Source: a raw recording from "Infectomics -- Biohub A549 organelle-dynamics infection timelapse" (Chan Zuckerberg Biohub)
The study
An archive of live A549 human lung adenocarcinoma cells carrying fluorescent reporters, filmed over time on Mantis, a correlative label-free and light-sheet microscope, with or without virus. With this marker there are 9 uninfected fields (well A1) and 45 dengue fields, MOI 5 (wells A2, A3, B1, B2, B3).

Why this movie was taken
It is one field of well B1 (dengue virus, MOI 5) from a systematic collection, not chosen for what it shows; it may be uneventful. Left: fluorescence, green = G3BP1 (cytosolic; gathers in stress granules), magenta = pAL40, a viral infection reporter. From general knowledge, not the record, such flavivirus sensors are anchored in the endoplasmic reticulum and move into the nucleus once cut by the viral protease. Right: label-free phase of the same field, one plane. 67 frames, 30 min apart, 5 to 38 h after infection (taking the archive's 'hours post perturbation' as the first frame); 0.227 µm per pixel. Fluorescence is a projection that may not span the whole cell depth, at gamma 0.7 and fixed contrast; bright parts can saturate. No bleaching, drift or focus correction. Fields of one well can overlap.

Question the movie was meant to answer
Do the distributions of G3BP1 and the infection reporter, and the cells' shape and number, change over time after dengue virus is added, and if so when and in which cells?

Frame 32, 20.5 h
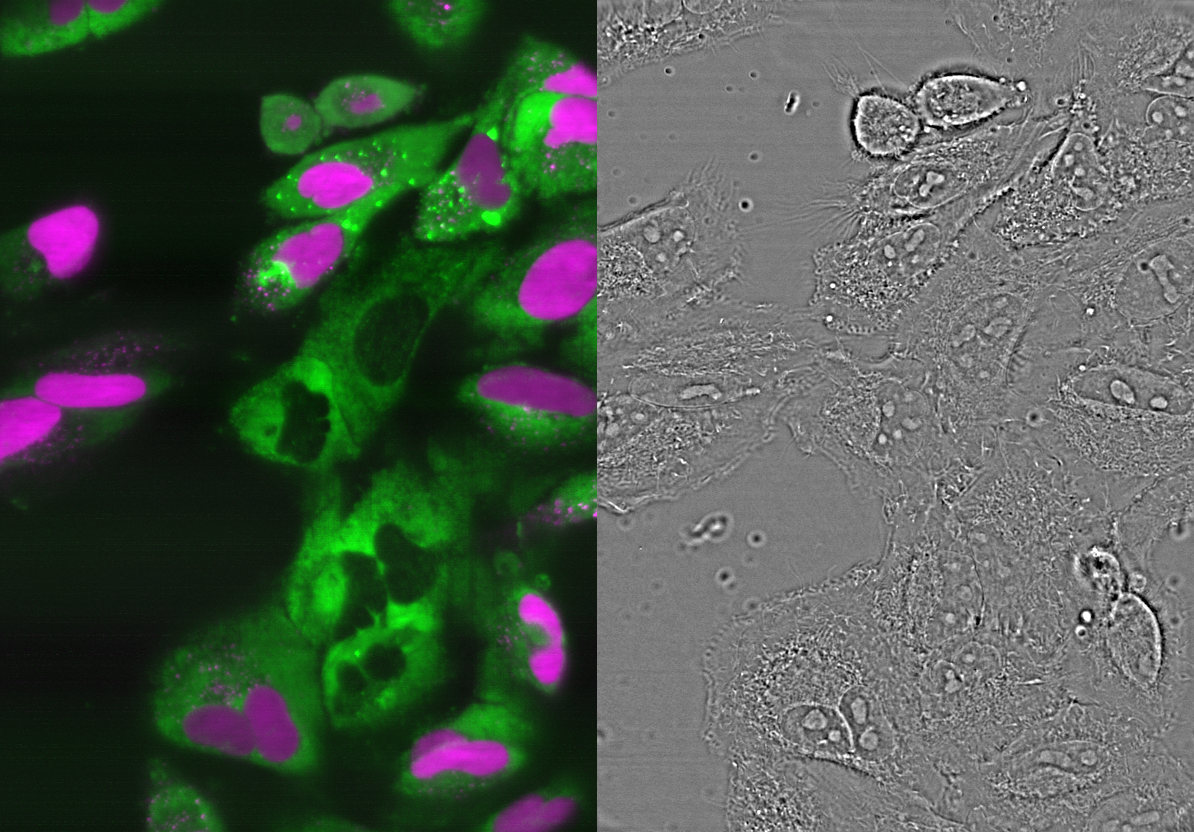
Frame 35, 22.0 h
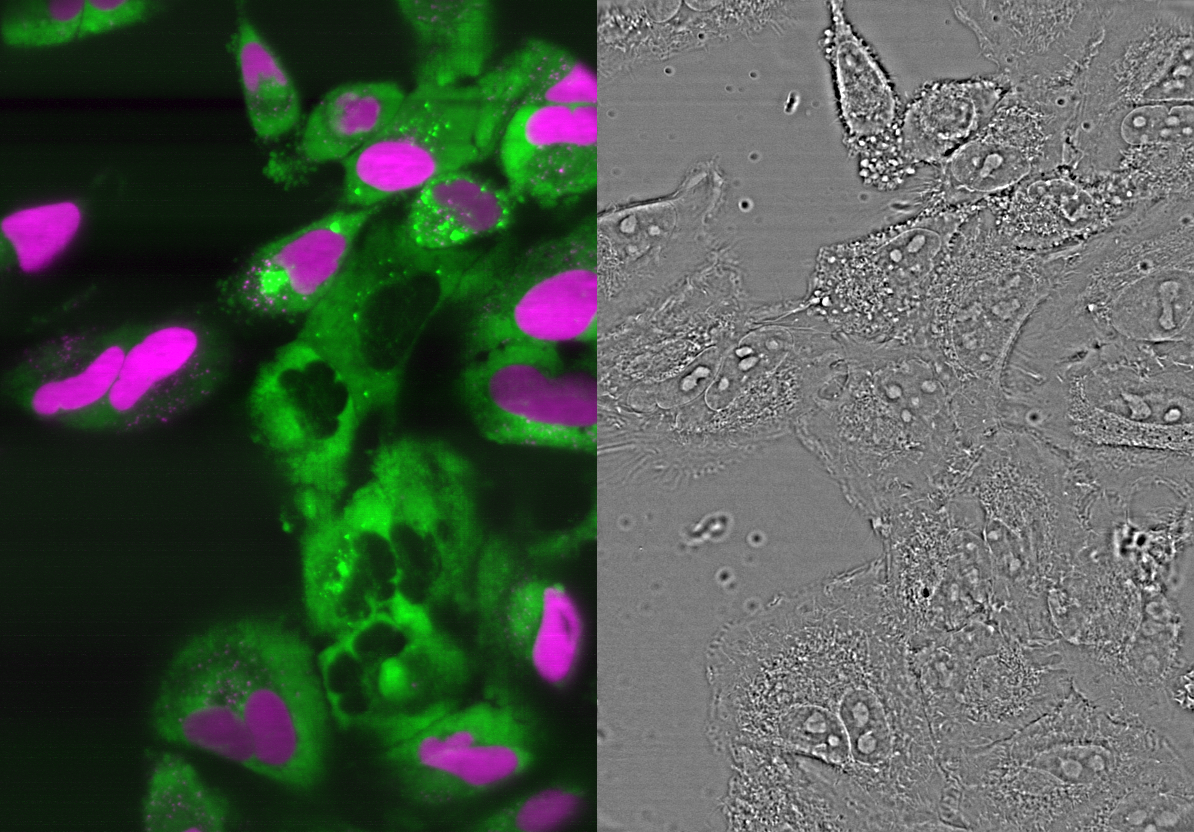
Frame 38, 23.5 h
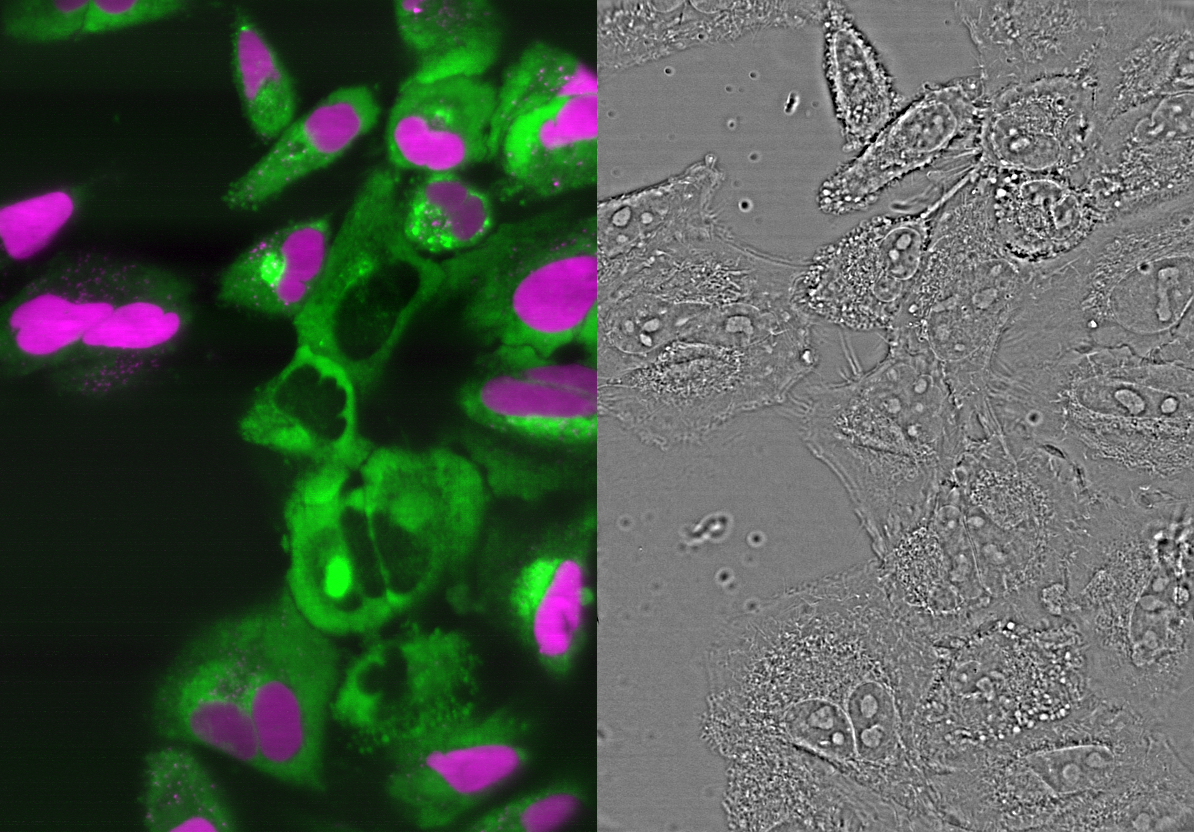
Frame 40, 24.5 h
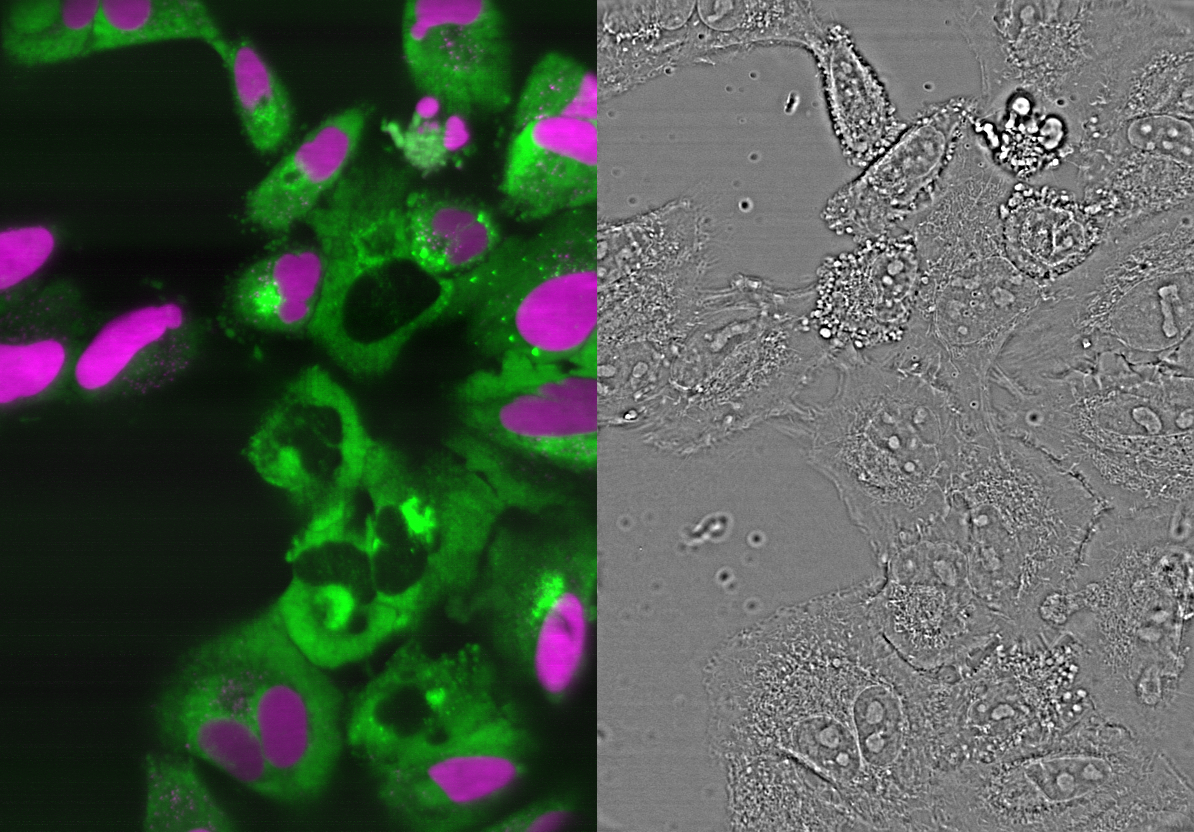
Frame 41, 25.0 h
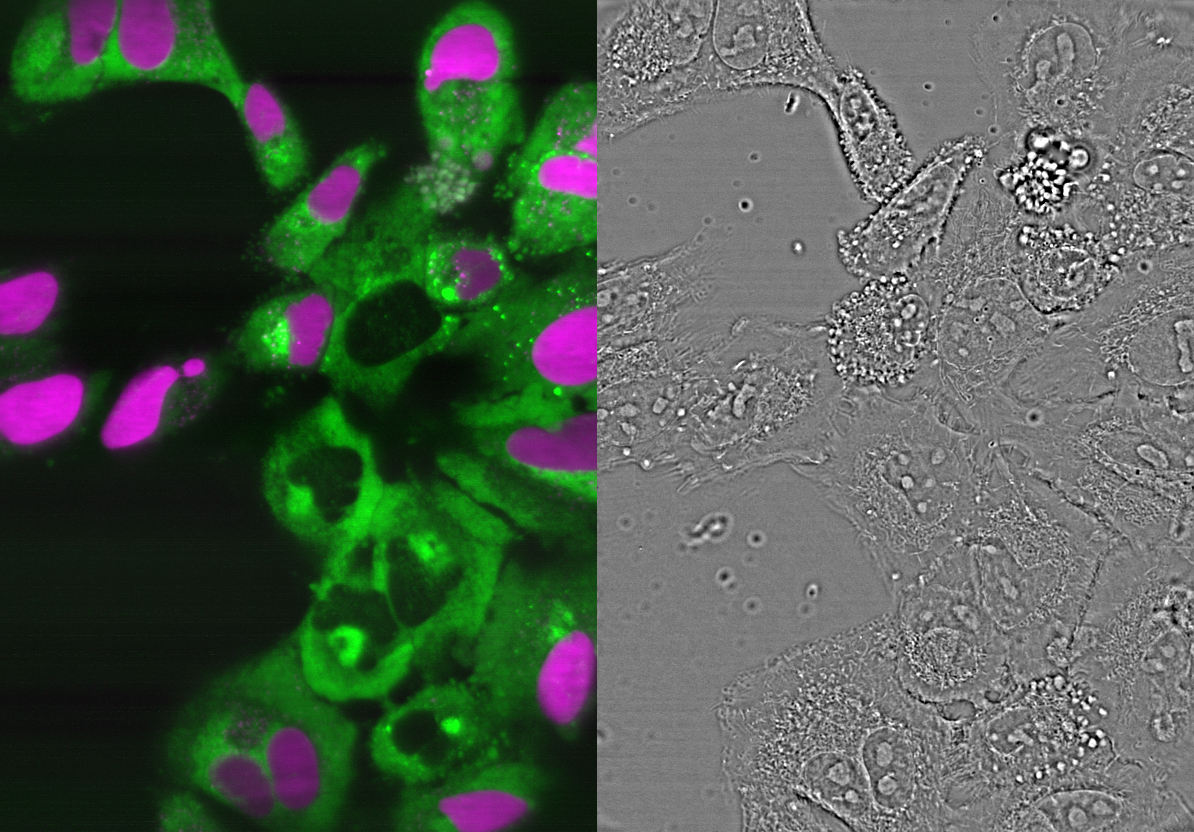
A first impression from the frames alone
A single G3BP1 cluster sits in a nuclear indentation for about 19 h among reporter puncta. Seen: from 19 h one irregular G3BP1 cluster forms beside the nucleus, among reporter puncta, and the nucleus dents, folds and briefly looks multi-lobed around it (31 h). G3BP1 enrichment stays there in some form to 38 h, becoming more diffuse late. Inference: classical stress granules are usually many, scattered and transient, so one long-lived juxtanuclear body suggests gathering at the centrosome, an aggresome-like deposit, or G3BP1 recruited to viral RNA or a perinuclear membrane compartment. Established: G3BP1 is reported to bind dengue RNA. Thick cytoplasm in the nuclear hollow could also contribute.

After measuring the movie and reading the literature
Stress-granule protein gathers beside the nucleus in dengue cells
In one followed cell from a dengue-infected well, a protein best known from small scattered stress granules collected in a large patch beside a dented nucleus and stayed there, ever more diffuse, for about 19 hours; several other cells formed similar patches for shorter times.

The tests that would give the cause cannot be run here: no viral RNA, ER, centrosome or diffuse green marker was filmed. Two that could have been were not: uninfected movies were seen at six stills each, and the fraction of infected cells with a patch was not counted.

The structure itself is real. In the lower cell of the pair, G3BP1 is diffuse at 18.5 h, clumped among reporter dots at 19 h, and one irregular body beside the nucleus at 19.5 h. Peak signal rises from 0.47 to saturation while the half-maximum area falls from 186 to 22 um2. The contrast ratio alone proves nothing: it was 5.9 before the body existed and 4-10 afterwards. The nucleus bends round the body, looks multi-lobed at 31 h, and a diffuse enrichment remains at 38 h. This 19 h persistence is one cell; its neighbour keeps a sharper body for about 10 h.

Similar patches occur in two paired cells in A2, at least three cells in A3 and one in B2, and in none of 12 uninfected stills from one well. They are shorter-lived, in one A3 cell intermittent. Some cells without visible nuclear reporter also carry patches, so a link to reporter cleavage is not shown. Detector counts rise in all four infected movies with the loose cut, but the strict cut falls in A2 and fires 4 and 10 times in the uninfected movies. It is only supportive.

Could processing produce it? The fluorescence is a projection of unknown depth, so the patch may lie above or below the nucleus edge, and lobes or the apparent hollow can be partly superposition; gamma and saturation flatten its interior. Sudden compaction at one site, followed over many frames, is hard to make that way, but thickness is not excluded for the late diffuse stage. No averaging or frame excerpting is involved.

The best explanation, inferred from other work, is G3BP1 drawn to the flavivirus compartment beside the nucleus. Zika and dengue gather ER there; Zika's is a ring with the centrosome inside, resembling the two A2 crescents round a dark core, which are strongly reduced between 35.5 and 36.5 h. In A549, Zika and West Nile compartments sit on one side of the nucleus. Nearest is PMC6613768: G3BP1 with Zika dsRNA in fixed cells. Against: G3BP1 is excluded from the SARS-CoV-2 organelle, and this body is smaller than published compartments. Fused stress granules or an aggresome remain possible.

New is modest: live timing for dengue, persistence in one cell, and crescents in two. Decisive next: dsRNA, NS3 and gamma-tubulin staining, a diffuse green control and cycloheximide.

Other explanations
1) Long-lived stress granules fused or gathered at the centrosome, about 20%. For: granules in the same cell, clumps merging at frames 29-30, intermittence in A3. Against: irregular, textured body beside round compact granules. Test not available: TIA1, poly(A) RNA, cycloheximide. 2) Aggresome, including deposit of the tagged protein itself, about 10%. For: juxtanuclear, late, dented nucleus; aggresomes reported in infected A549; expression level unknown. Against: bright uninfected cells in 12 stills did not show it. Overlaps with the main reading. 3) Thick cytoplasm in the nuclear hollow or contraction before death, about 10%. For: ratio already 5.9x before the body appeared; the cell retracts and carries edge blebs from about 21-24 h; late signal diffuse. Against: peak jumps from 0.47 to saturation while area falls from 186 to 22 um2, texture, and patches in spread A2 and B2 cells. No diffuse green control, so not excluded. 4) Reporter bleed-through, below 3%: red dots are separate from the green body and ring red stays 0.02-0.03. Red at the green peak varies, 0.03-0.27, from dots near or in the body.

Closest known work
Nearest: PMC6613768 (opened): Zika, Huh7, fixed at one day; G3BP1 goes from diffuse to strong colocalisation with dsRNA and copurifies with replication complexes. Same protein and relocalisation; virus, cell and lack of time-lapse differ. PMC4081823 (opened): dengue-2, Huh7, fixed; G3BP1 colocalises with dengue RNA in punctate patterns; no large juxtanuclear body in the passages read. PMC10754076 (opened): live Zika ER clusters merge and converge beside the nucleus; dengue also uses such compartments; G3BP1 not mentioned in the passages returned. PMC13288479 (opened): Zika/West Nile aggresome-like clusters at the centrosome in A549; G3BP1 granules in about 30% of West Nile-infected cells. PMC13517270 (opened): toroidal Zika compartment with centrosome in the core. PMC10830107 (opened): G3BP1 excluded from the SARS-CoV-2 organelle, against. Abstract only: PMC8699624, toroidal Zika viroplasm; PMC12282152, arterivirus recruits G3BP1 to replication sites. Left as new: the live time course for dengue in single cells, the crescent in 2 cells and its fast loss.

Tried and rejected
Automatic nuclear tracking usable to frame 57, then merged or wrong; replaced by hand anchors. First body detector dominated by nucleus edges, discarded; a check gave no output. Third detector, 23 frames per movie, not normalised to cell number, hits not verified one by one. Bodies of at least 4 um2 per frame, early (frames up to 25) to late (from 31): B1 4.8 to 12.2, A2 9.6 to 13.4, A3 5.0 to 7.5, B2 2.9 to 6.8; uninfected 1.8 to 1.8 and 4.8 to 2.1. Strict (at least 12 um2 and 2.5x): B1 0.67 to 3.85, A3 0.78 to 1.08, B2 0 to 0.85, A2 2.44 to 1.62 (falls); uninfected 0.11 to 0.23 and 0.67 to 0.23. Against specificity: the strict detector also fired 4 and 10 times in the two uninfected movies in all, against 11 in B2 in all; those uninfected hits were not inspected. Peak/cytoplasm ratio rejected as proof (5.9x before the body). Not run: watching the uninfected movies in full, counting the fraction of infected cells, thickness control (one phase plane, no diffuse green protein).

